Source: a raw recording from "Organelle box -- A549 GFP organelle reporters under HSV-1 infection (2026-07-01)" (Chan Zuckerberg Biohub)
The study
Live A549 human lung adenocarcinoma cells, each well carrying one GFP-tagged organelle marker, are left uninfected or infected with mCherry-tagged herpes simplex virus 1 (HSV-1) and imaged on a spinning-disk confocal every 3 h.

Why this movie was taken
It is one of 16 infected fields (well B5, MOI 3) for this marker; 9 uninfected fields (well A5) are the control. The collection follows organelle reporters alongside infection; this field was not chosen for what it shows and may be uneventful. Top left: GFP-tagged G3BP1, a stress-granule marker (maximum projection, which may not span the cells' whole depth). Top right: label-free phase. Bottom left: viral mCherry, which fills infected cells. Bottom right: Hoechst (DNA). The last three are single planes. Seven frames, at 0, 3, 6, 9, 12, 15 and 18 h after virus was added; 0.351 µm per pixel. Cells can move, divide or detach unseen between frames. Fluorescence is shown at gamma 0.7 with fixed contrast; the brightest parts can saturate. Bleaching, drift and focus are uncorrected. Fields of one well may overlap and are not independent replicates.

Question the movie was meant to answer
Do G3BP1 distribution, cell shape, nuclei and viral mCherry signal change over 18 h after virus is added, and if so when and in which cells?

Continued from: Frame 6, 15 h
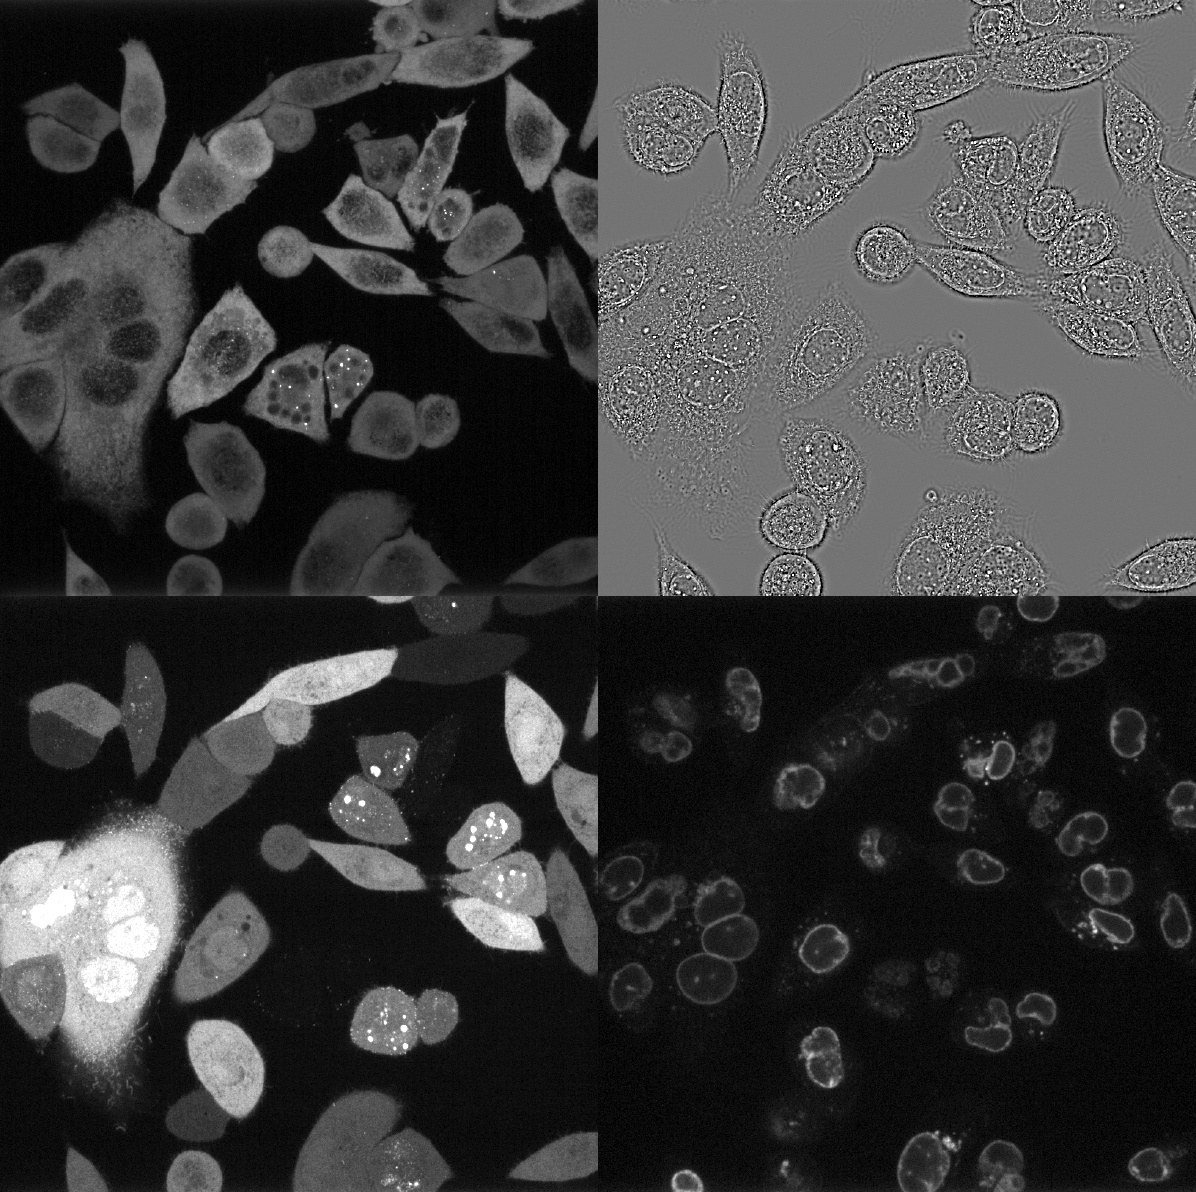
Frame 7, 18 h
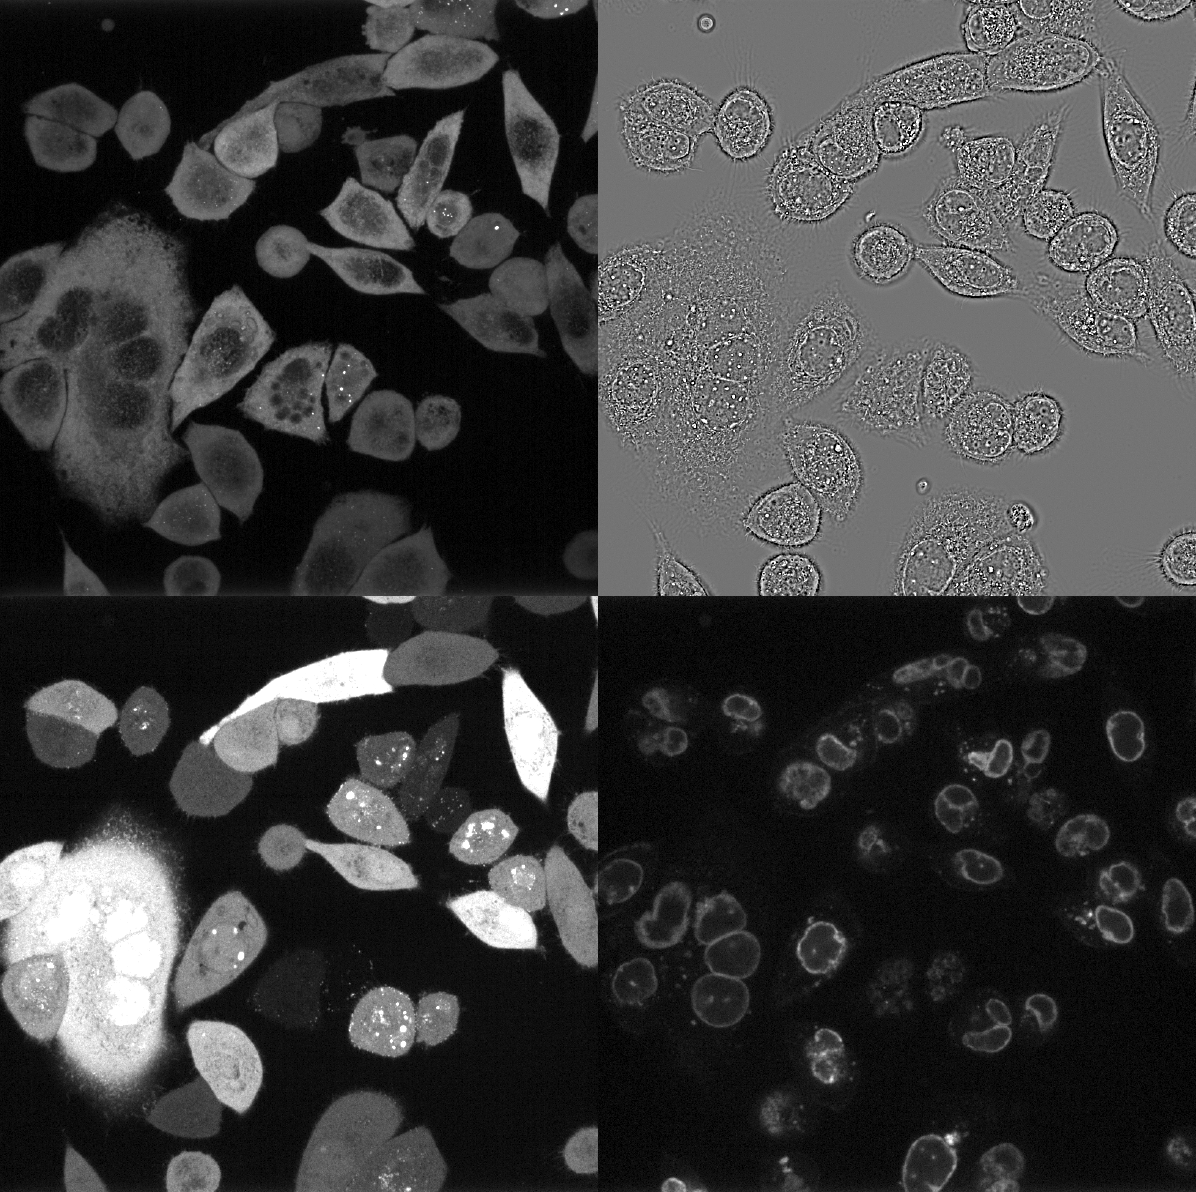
HSV-1 expression now reaches most of the former granule-bearing holdouts. The elongated member of the upper probable-daughter pair gains diffuse mCherry and nuclear foci while its granules, already much reduced at 15 h, become sparse. This fits viral suppression, but most of the loss came before mCherry was more than faint, so spontaneous resolution is equally possible. Its rounder partner retains granules despite faint mCherry, and one strongly infected right-hand cell carries a single bright G3BP1 spot. In the lower pair, the larger cell shows weak diffuse mCherry with fewer granules, while its sister keeps several and remains nearly mCherry-negative.

The central G3BP1-bright cell develops distinct mCherry foci over its nucleus, suggesting progression to later viral production. Both right-hand cells with nuclear foci now show uniform G3BP1 across nucleus and cytoplasm, with a further fall in level, so loss of nuclear exclusion has spread; both have also shortened, which adds some overlap in the projection. Several infected cells shorten or round up, including the former spindle cell at upper left, consistent with weakening adhesion, but most stay attached.

The multinucleate cell's mCherry saturates, and its lower-left neighbour still resists fusion. Its upper-left neighbour is also bounded by a dark seam, so that cell has probably remained separate.

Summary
HSV-1 uses the cytoplasm's translation machinery to express its genes and copies its DNA in the nucleus, while double-stranded RNA can activate PKR, stall translation and drive G3BP1 into granules. At 0 h the A549 cells are mostly spread, with diffuse G3BP1 and no mCherry. Many contract by 3–6 h, before most show mCherry, and some later respread; cells in three uninfected fields kept spreading and dividing. Weak mCherry appears at 6 h, rises unevenly by 9 h and reaches nearly all cells by 18 h. Nuclear foci enlarge in a subset, and chromatin increasingly forms a Hoechst rim, consistent with expanding replication compartments. G3BP1 stays largely diffuse in infected cells, and in two of them it fades and loses its nuclear exclusion by 15–18 h. The clearest granules appear at 12 h in four probable daughters of two mCherry-negative cells whose mitosis looks faulty. Their granules halve by 15 h, while mCherry is still faint or absent, and some persist at 18 h. Viral suppression of granules is therefore possible but not shown, and the movie measures neither PKR activity nor translation. A multinucleate cell, probably a syncytium, becomes one of the strongest expressers.

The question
The movie answers partly. Viral mCherry clearly changes: it is absent at 0 and 3 h, covers about 17% of cell area at 6 h, 65% at 9 h and nearly all by 18 h, at very unequal levels. Shape changes earlier, at 3–6 h, without matching mCherry cell by cell; the uninfected fields do not contract, so this goes with the infected well. Hoechst rims are evident in many infected cells from 9 h. Diffuse G3BP1 falls by about a third, against about 15% or less in the uninfected fields, so bleaching alone does not explain it. G3BP1 granules are mainly in cells with little or no mCherry at 12–15 h, but the link is loose. One upper cell lost its granules while mCherry-negative. An uninfected cell formed many granules at 15 h that had cleared by 18 h. In another infected field, a cell with mCherry and nuclear foci kept its granules from 12 to 18 h. The 3 h gaps, few granule-bearing cells and only one well per condition limit the answer.

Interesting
1. The granule-bearing daughters may link faulty mitosis to stress. At 9 h their mothers have scattered chromatin, unlike the plates in many uninfected mitoses, and the daughters hold several small Hoechst bodies. ICP0 destroys centromere proteins and causes division without chromosome segregation in other work (PMC3447814), so these cells may have been infected before mCherry was visible. Confidence is moderate for division and micronuclei, low for the link. Faster imaging with lamin, G3BP1, ICP0 and phospho-eIF2α staining, plus PKR or RNase L knockout, would test it.

2. Infected cells show two mCherry patterns. Some carry large nuclear foci with modest cytoplasmic signal, while several elongated cells are very bright but lack prominent foci at 15–18 h. These could be different infection stages or blocked assembly. Two of the cells with foci also lose G3BP1 nuclear exclusion. The difference is clear, its cause uncertain; ICP8 and capsid staining, with viral DNA labelling, could separate them.

3. The binucleate cell probably becomes a syncytium with about four nuclei, expressing early, perhaps because it pooled several infections. Two neighbours keep borders despite contact. Fusion is likely but was not caught directly; membrane labelling, frequent imaging and glycoprotein B-deficient virus would test it.

